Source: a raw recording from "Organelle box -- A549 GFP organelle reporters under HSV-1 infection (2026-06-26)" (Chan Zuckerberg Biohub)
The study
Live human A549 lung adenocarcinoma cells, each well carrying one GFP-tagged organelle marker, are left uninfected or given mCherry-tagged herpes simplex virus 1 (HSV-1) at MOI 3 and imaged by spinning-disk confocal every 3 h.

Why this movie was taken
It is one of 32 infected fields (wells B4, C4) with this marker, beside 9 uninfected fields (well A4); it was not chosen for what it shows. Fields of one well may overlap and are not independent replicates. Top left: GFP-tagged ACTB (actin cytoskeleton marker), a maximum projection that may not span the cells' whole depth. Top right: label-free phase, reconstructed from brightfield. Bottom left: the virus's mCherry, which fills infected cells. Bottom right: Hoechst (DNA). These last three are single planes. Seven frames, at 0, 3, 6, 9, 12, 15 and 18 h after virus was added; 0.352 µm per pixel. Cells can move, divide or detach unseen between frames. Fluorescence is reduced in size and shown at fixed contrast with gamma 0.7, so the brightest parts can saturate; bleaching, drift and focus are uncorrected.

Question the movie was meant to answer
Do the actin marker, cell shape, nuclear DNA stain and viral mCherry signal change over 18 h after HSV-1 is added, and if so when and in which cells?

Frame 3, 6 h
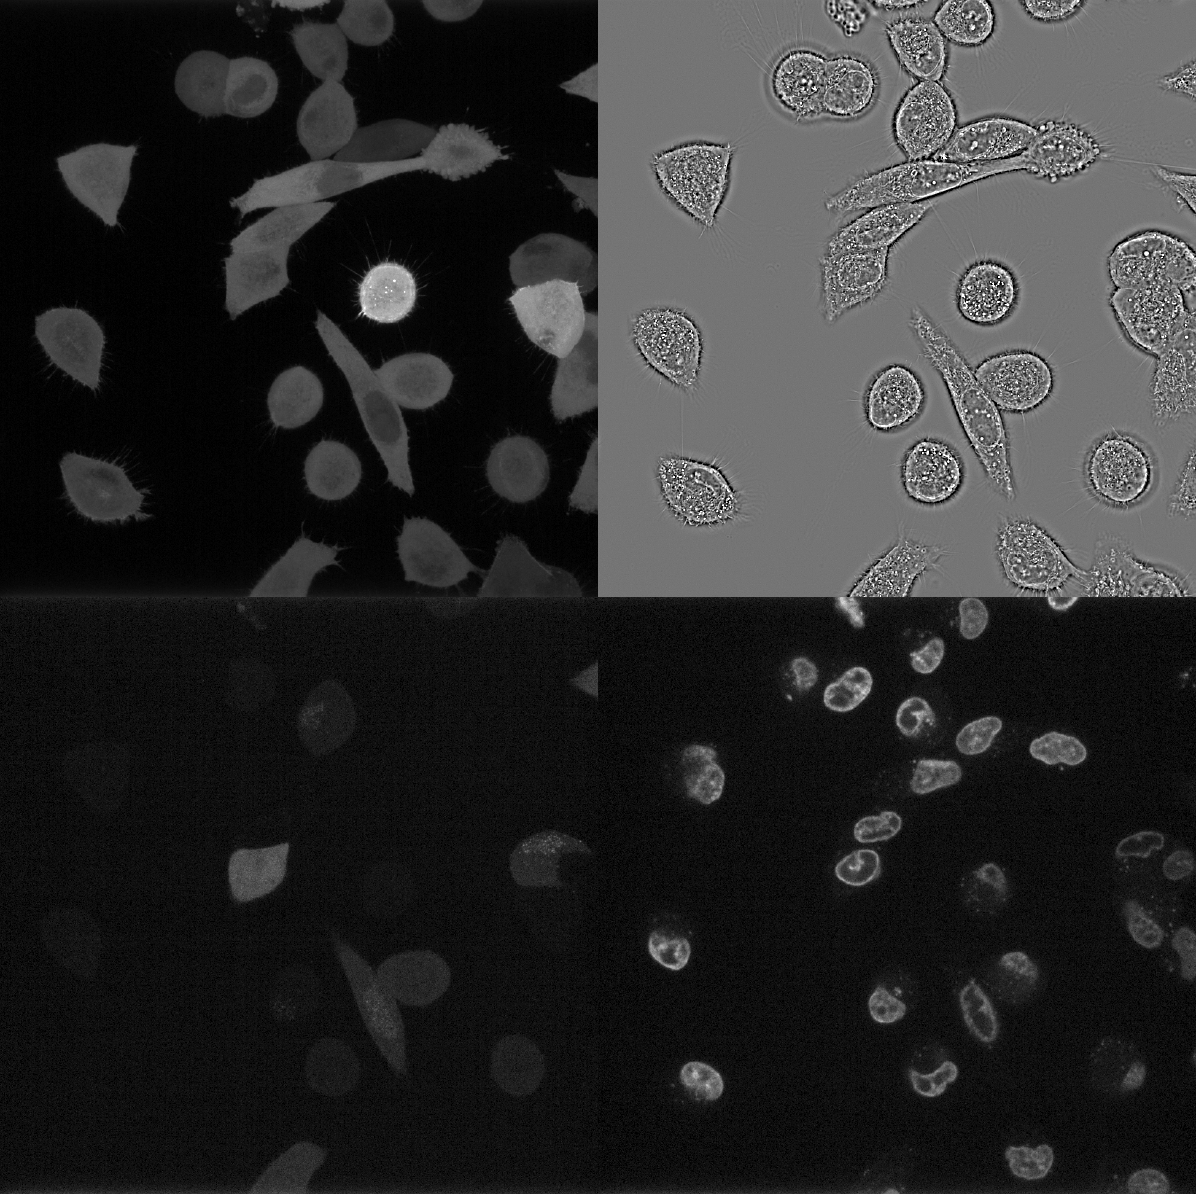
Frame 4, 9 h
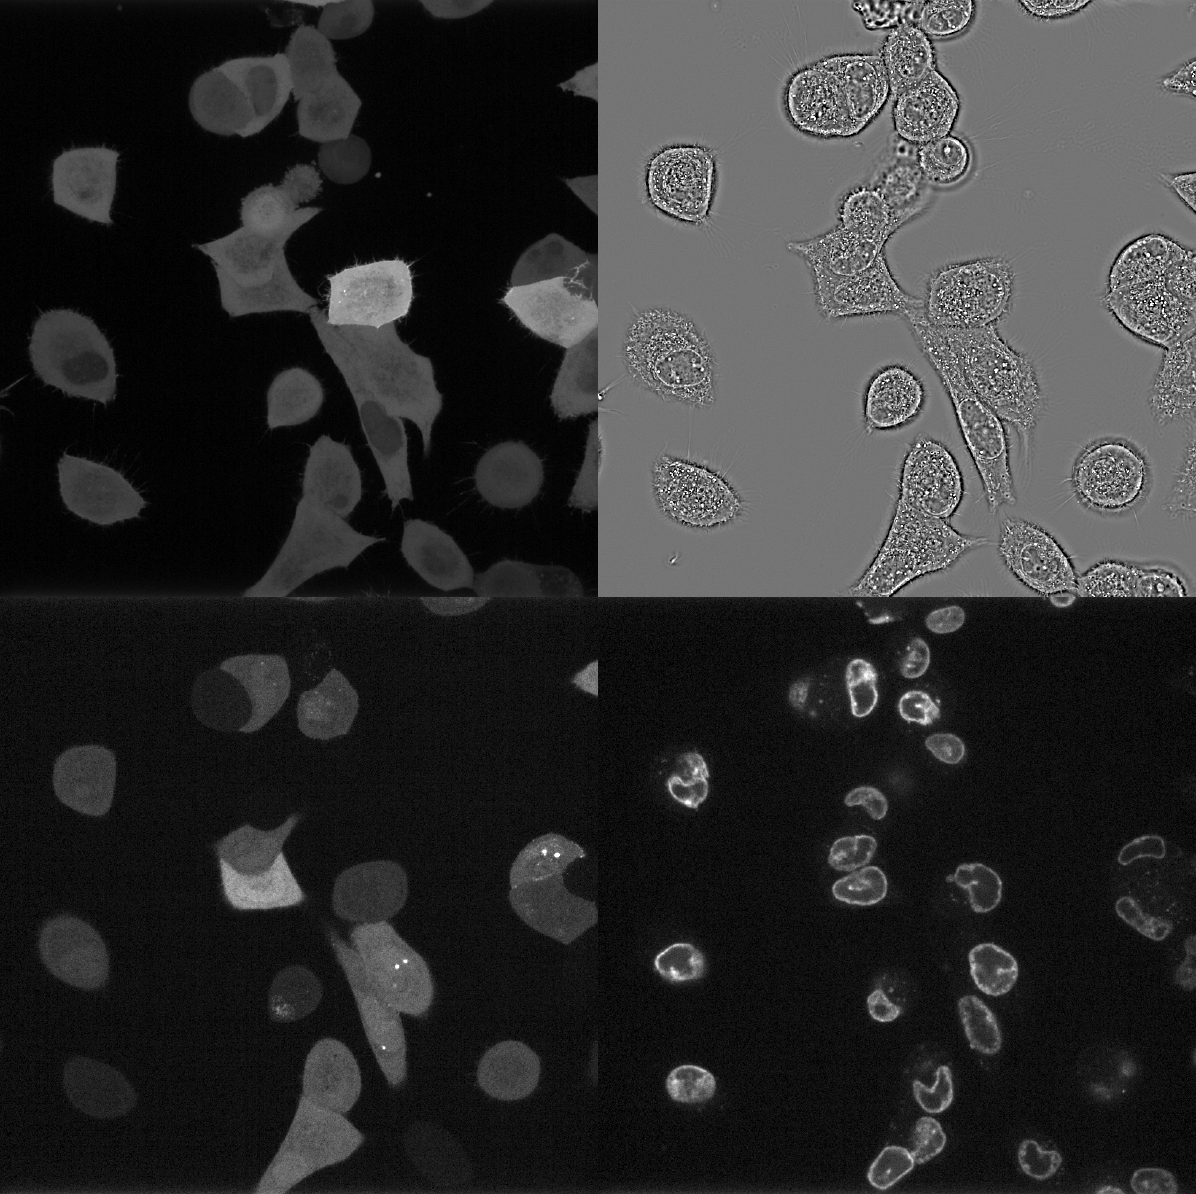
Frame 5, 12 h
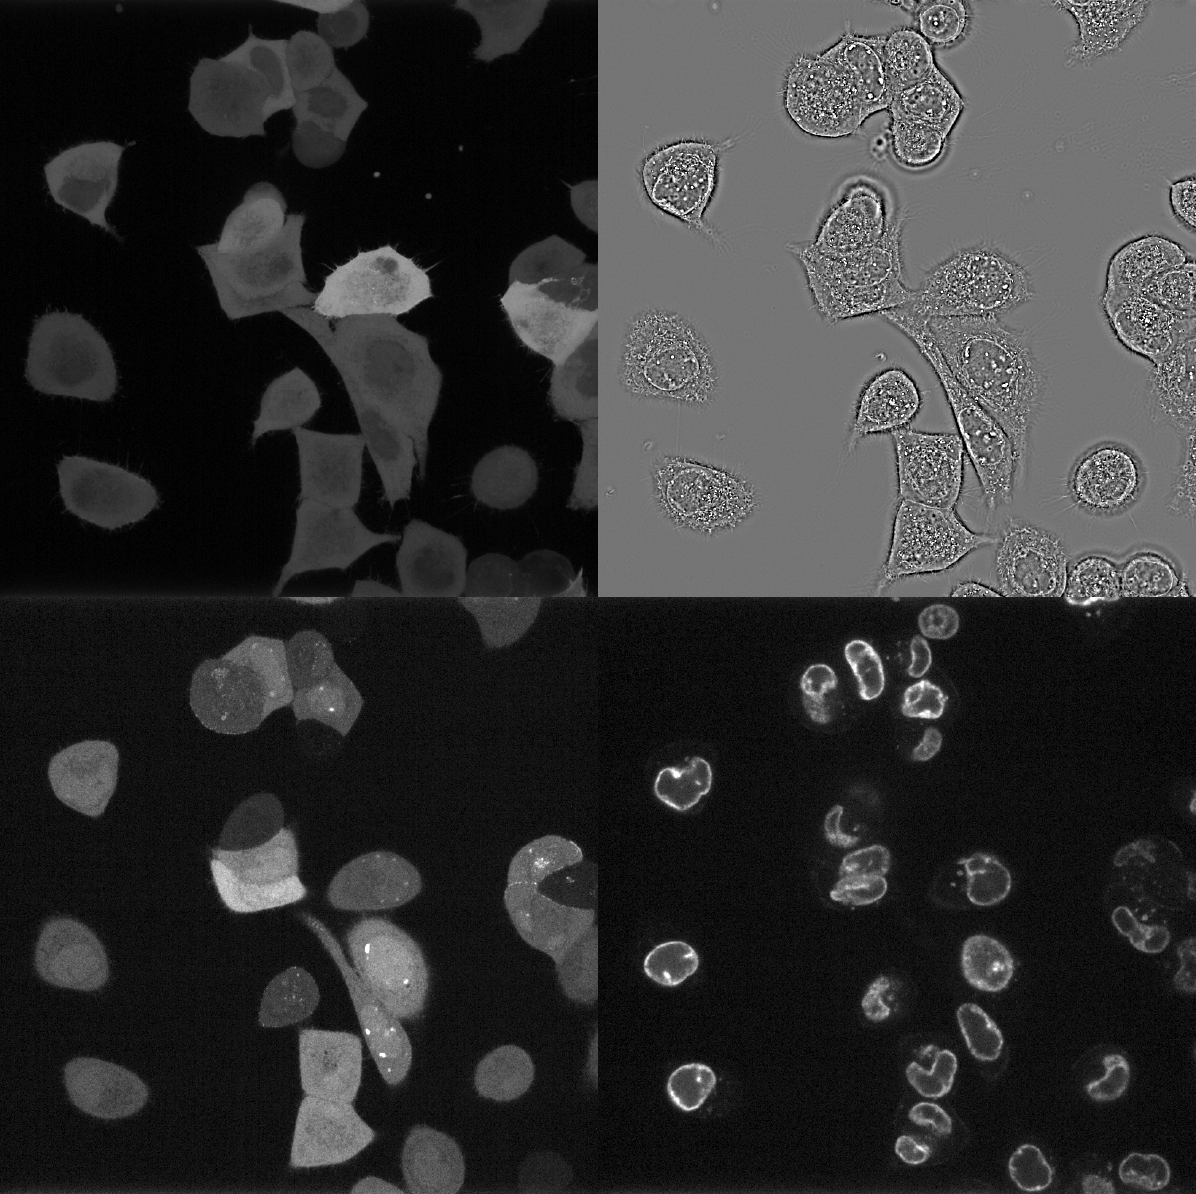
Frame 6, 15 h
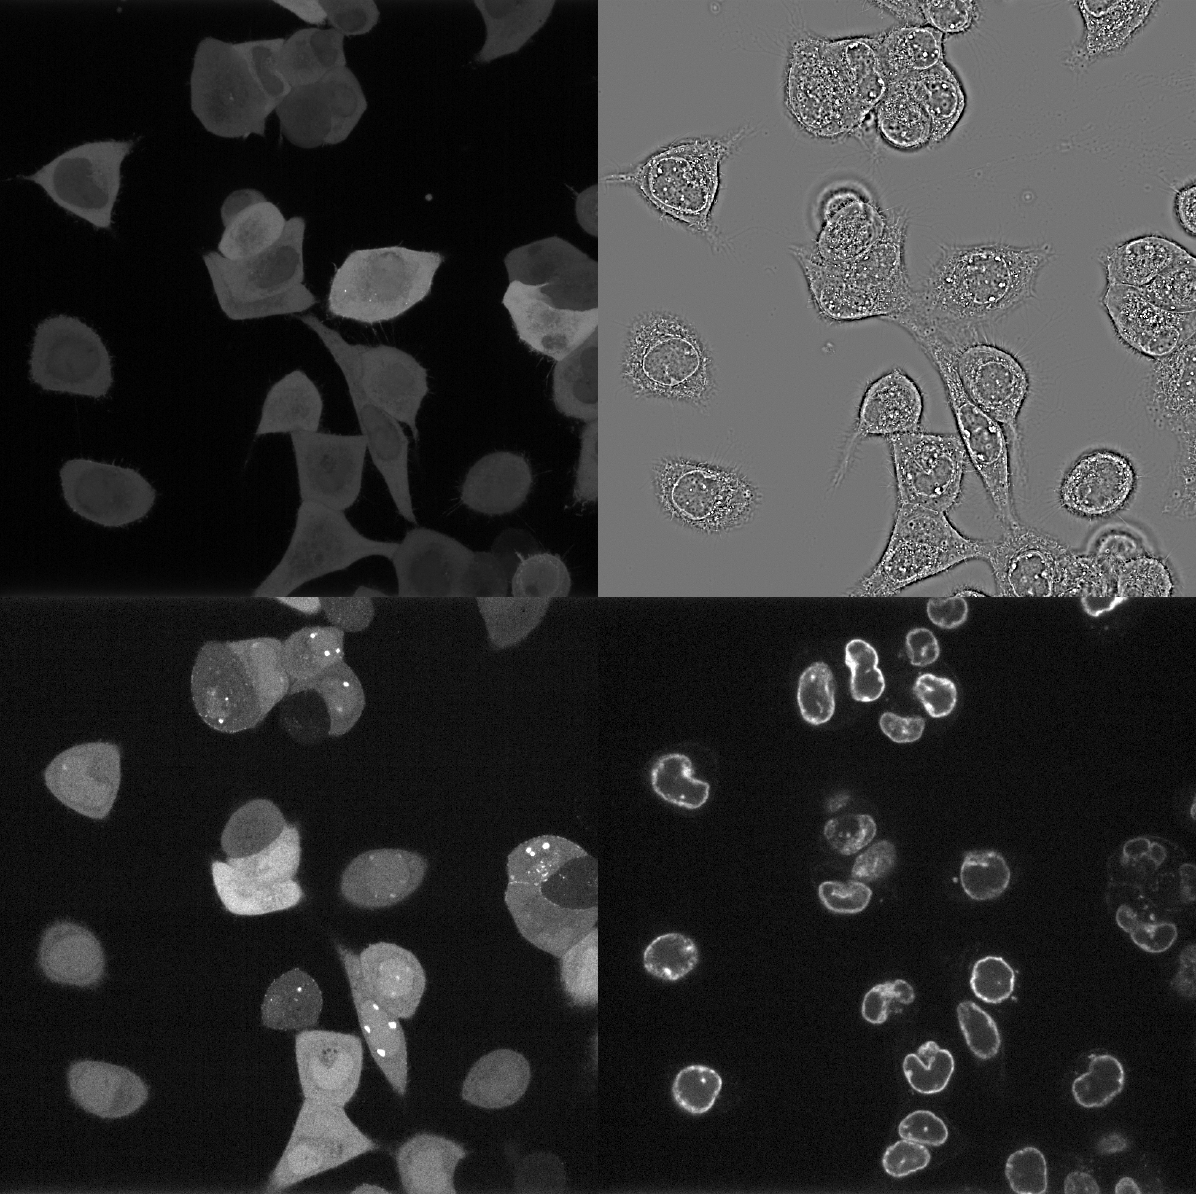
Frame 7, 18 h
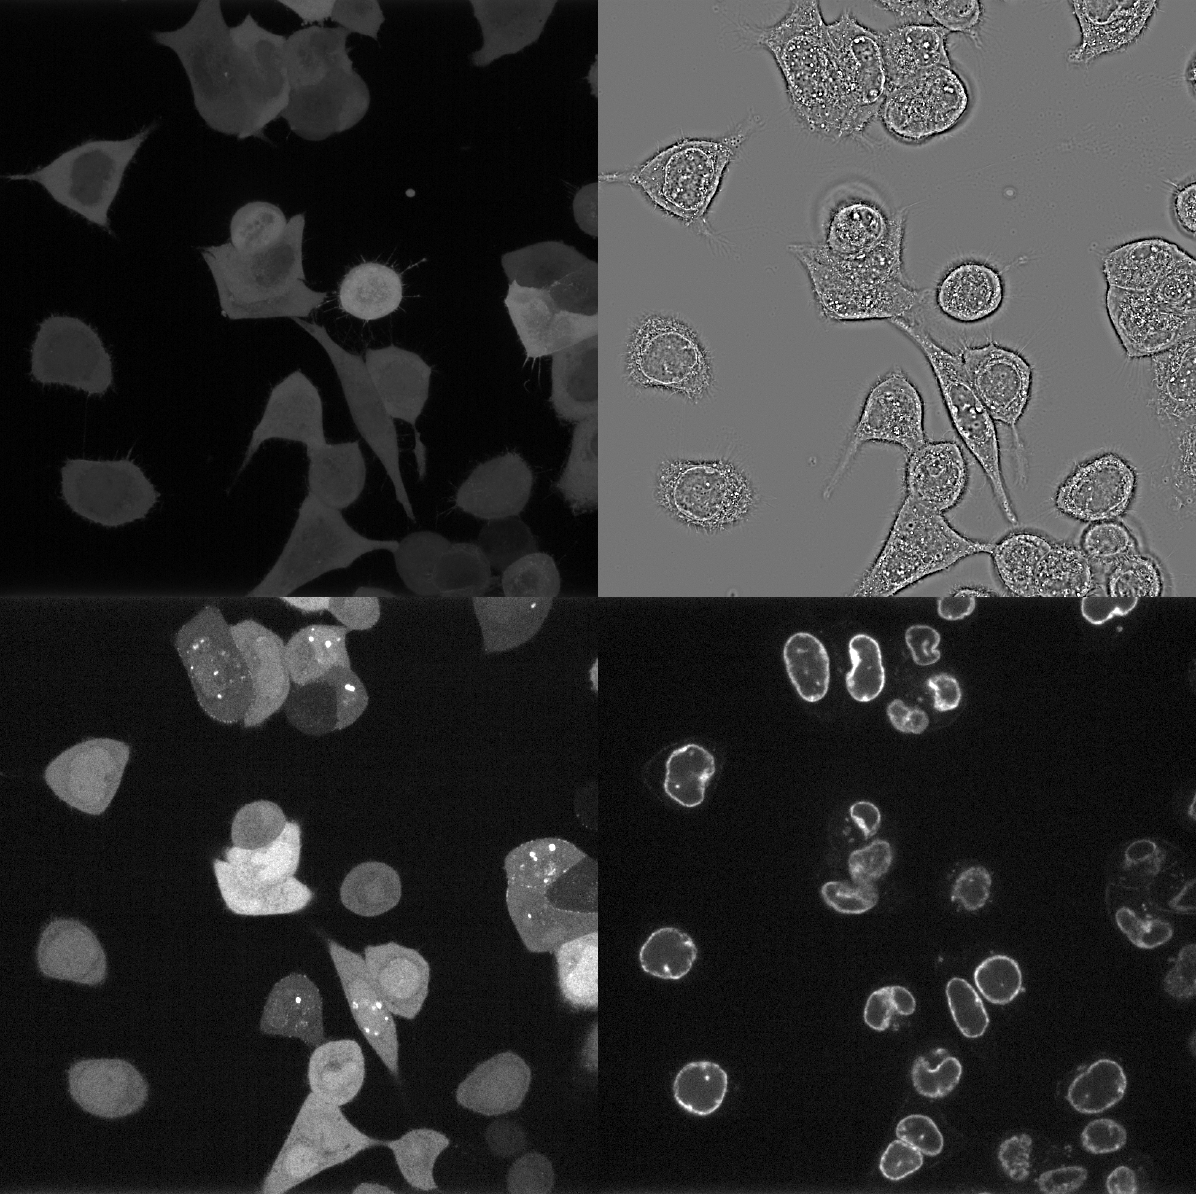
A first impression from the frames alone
Nuclear mCherry puncta do not follow total mCherry: a dim cell has them, the brightest cell does not. Seen: the teardrop cell stays mCherry-dim but carries bright puncta over its nucleus. The central-pair partner that expresses first and most strongly remains diffuse and shows no comparable puncta through 18 h. Inference: simple concentration-driven aggregation of the reporter is a poor explanation. Puncta may mark a cell-dependent stage or failure of viral assembly, or binding of the reporter to a nuclear structure. How the mCherry is attached to the virus is not stated, so its identity is open.

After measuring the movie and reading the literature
Viral glow only weakly predicts bright dots
In cells infected with a red-glowing herpes virus, some dim cells form bright red dots in or beside the nucleus while the brightest cells can lack them: overall redness predicts the dots weakly at 9-15 h and not detectably at 18 h.

Herpes simplex virus builds its capsids in the nucleus, and when a capsid protein carries a fluorescent tag, bright nuclear spots can mark capsids or clumps of capsid protein. Here the tag's attachment is not given, and no capsid stain, genotype or mCherry z-stack exists, so what the spots are is untested.

The first reader's contrast is real late in the movie. At 15-18 h the dim teardrop cell (level 177 at 18 h) has foci over 700 above background; the bright central pair has none. Foci of that size planted in the pair were always found at 15 h, and at 18 h in 95% of trials in one nucleus but 17% in the other, where the display clips. Before 15 h the teardrop's weaker foci would mostly have been missed in the brighter partner, so the contrast is not established there. The last teardrop focus lies between Hoechst lobes and may be perinuclear.

Across four infected fields in two wells, total mCherry is a weak guide, not an irrelevant one. With fixed thresholds, cells with foci were somewhat brighter at 9-15 h (rho 0.19-0.26), and not detectably so at 18 h (0.10; foci in 19 of 75 dimmer and 19 of 74 brighter nuclei), though one field and the lowest threshold stayed positive. My earlier near-zero values came from a threshold that rises with brightness. None of 149 uninfected nucleus-frames had foci. Bleed-through is excluded; clipping and the single plane could hide foci in bright cells but not create them in dim ones.

Focus status tends to persist: 8 of 10 nuclei with foci at 9 h had them at 18 h, while 5 of 23 without gained them. The other detector gave 13 of 13 and 2 of 20, but 7 of those 20 had a focus at some later frame and two of the 13 scored none in between. Nuclei with foci more often had extranuclear dots (10 of 38 against 3 of 111), though most did not.

So total reporter concentration alone does not decide focus formation, but contributes or travels with it. Aggregates of a tagged structural protein are the likeliest identity: PMC3432071 describes them with tagged VP26 in a time-dependent subset of nuclei. Ordinary differences between infected cells may suffice. A stock mixing fused and soluble mCherry is possible, since tagged-VP26 stocks can vary or revert (PMC4664988; PMC5977239), but nothing here tests it; neighbour clustering does not survive correction, and DNA margination differs between fields.

What remains new is small: a weak, time-dependent link between total mCherry and foci, with partial persistence. Its use is a caution against reading total mCherry as one measure of infection.

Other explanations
1. Concentration-driven aggregation: a weak positive relation at 9-15 h (rho 0.19-0.26 at >=100; 0.33 at >=60, 9 h) supports a contribution; 19 of 75 dimmer-half nuclei with foci at 18 h and the teardrop/pair contrast show total level is not sufficient; about 0.15 as main cause. 2. Infection stage: 5 of 23 (2 of 20 by the other detector) focus-free nuclei gained foci by 18 h, 7-8 at some point, so conversion occurs; Hoechst rim/core shows no pooled difference (p=0.93, 34 v 70 nuclei), but fields differ (C4_0 1.59 with foci v 2.25 without; main 1.60 v 1.80), so a stage difference is not excluded; about 0.25. 3. Mixed stock, fused and soluble mCherry: fits persistence and bright cells with foci; neighbour clustering had p<0.05 in 7 of 16 field-by-time tests (smallest 0.008), none surviving correction for 16, and split nuclear lobes could inflate it; about 0.2. 4. Plane/detection limit: real for foci under about +300 in the pair and for one nucleus at 18 h; cannot make bright foci in dim cells; about 0.1 as whole explanation. 5. PML, nucleolar or replication-compartment binding: no marker; about 0.15. These overlap.

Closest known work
Nearest: PMC3432071 (opened, passages; VP26 tagging study). Tagged HSV-1 VP26 makes nuclear aggregates, often without capsids, depending on fluorophore, tag position, cell type and progression; nuclei classed none/single/grainy/aggregated, aggregates in 25% at 6 h and 70% at 10 h for one GFP-VP26 strain. Same: foci in only some nuclei. Differs: known tags; in passages read, no per-cell focus-versus-total-level test or tracking. Left as new: only that weak, time-dependent relation and partial persistence with an unidentified mCherry tag in A549. PMC4664988 (opened, passages; review): assemblons as dead-end capsid-protein aggregates, expression level and dimerization promote them, FP-VP26 stocks can be mixed or revert. Differs: no such cell classes in passages read. PMC5977239 (opened, passages; HSV-2 VP26-mNeonGreen): cytoplasmic dots, nuclear and membrane fluorescence; some cells with no distinct pattern; earlier constructs reverted to non-fluorescent. Differs: HSV-2, no aggregates. PMC12153267 (opened, passages): late-protein reporter level against progeny, no foci. PMC12716837 (opened, passages): eYFP-VP26 dots as capsids or clusters; cells progress at different rates. PMC6570482 (not opened): HSV-1 single-cell heterogeneity.

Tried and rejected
Rejected: GFP/Hoechst bleed-through; camera origin (0 of 149 uninfected nucleus-frames). Narrowed on recheck: the claim that foci are unrelated to total mCherry (fixed thresholds give weak positive relations at 9-15 h); the claim that classes are fixed (conversions and frames with 0 foci); and 'usually carry' extranuclear dots (under half do). Inconclusive: Hoechst rim as stage marker; neighbour clustering. Two detectors scale with local noise or level and lose sensitivity in bright cells; the fixed-threshold one can instead gain noise hits in bright cells at its lowest setting. Checks failed part-way and were rerun. The display is gamma-coded, downsized and clipped, and mCherry is one plane, not a projection: clipping and plane choice could hide foci in bright cells but not create foci in dim ones.

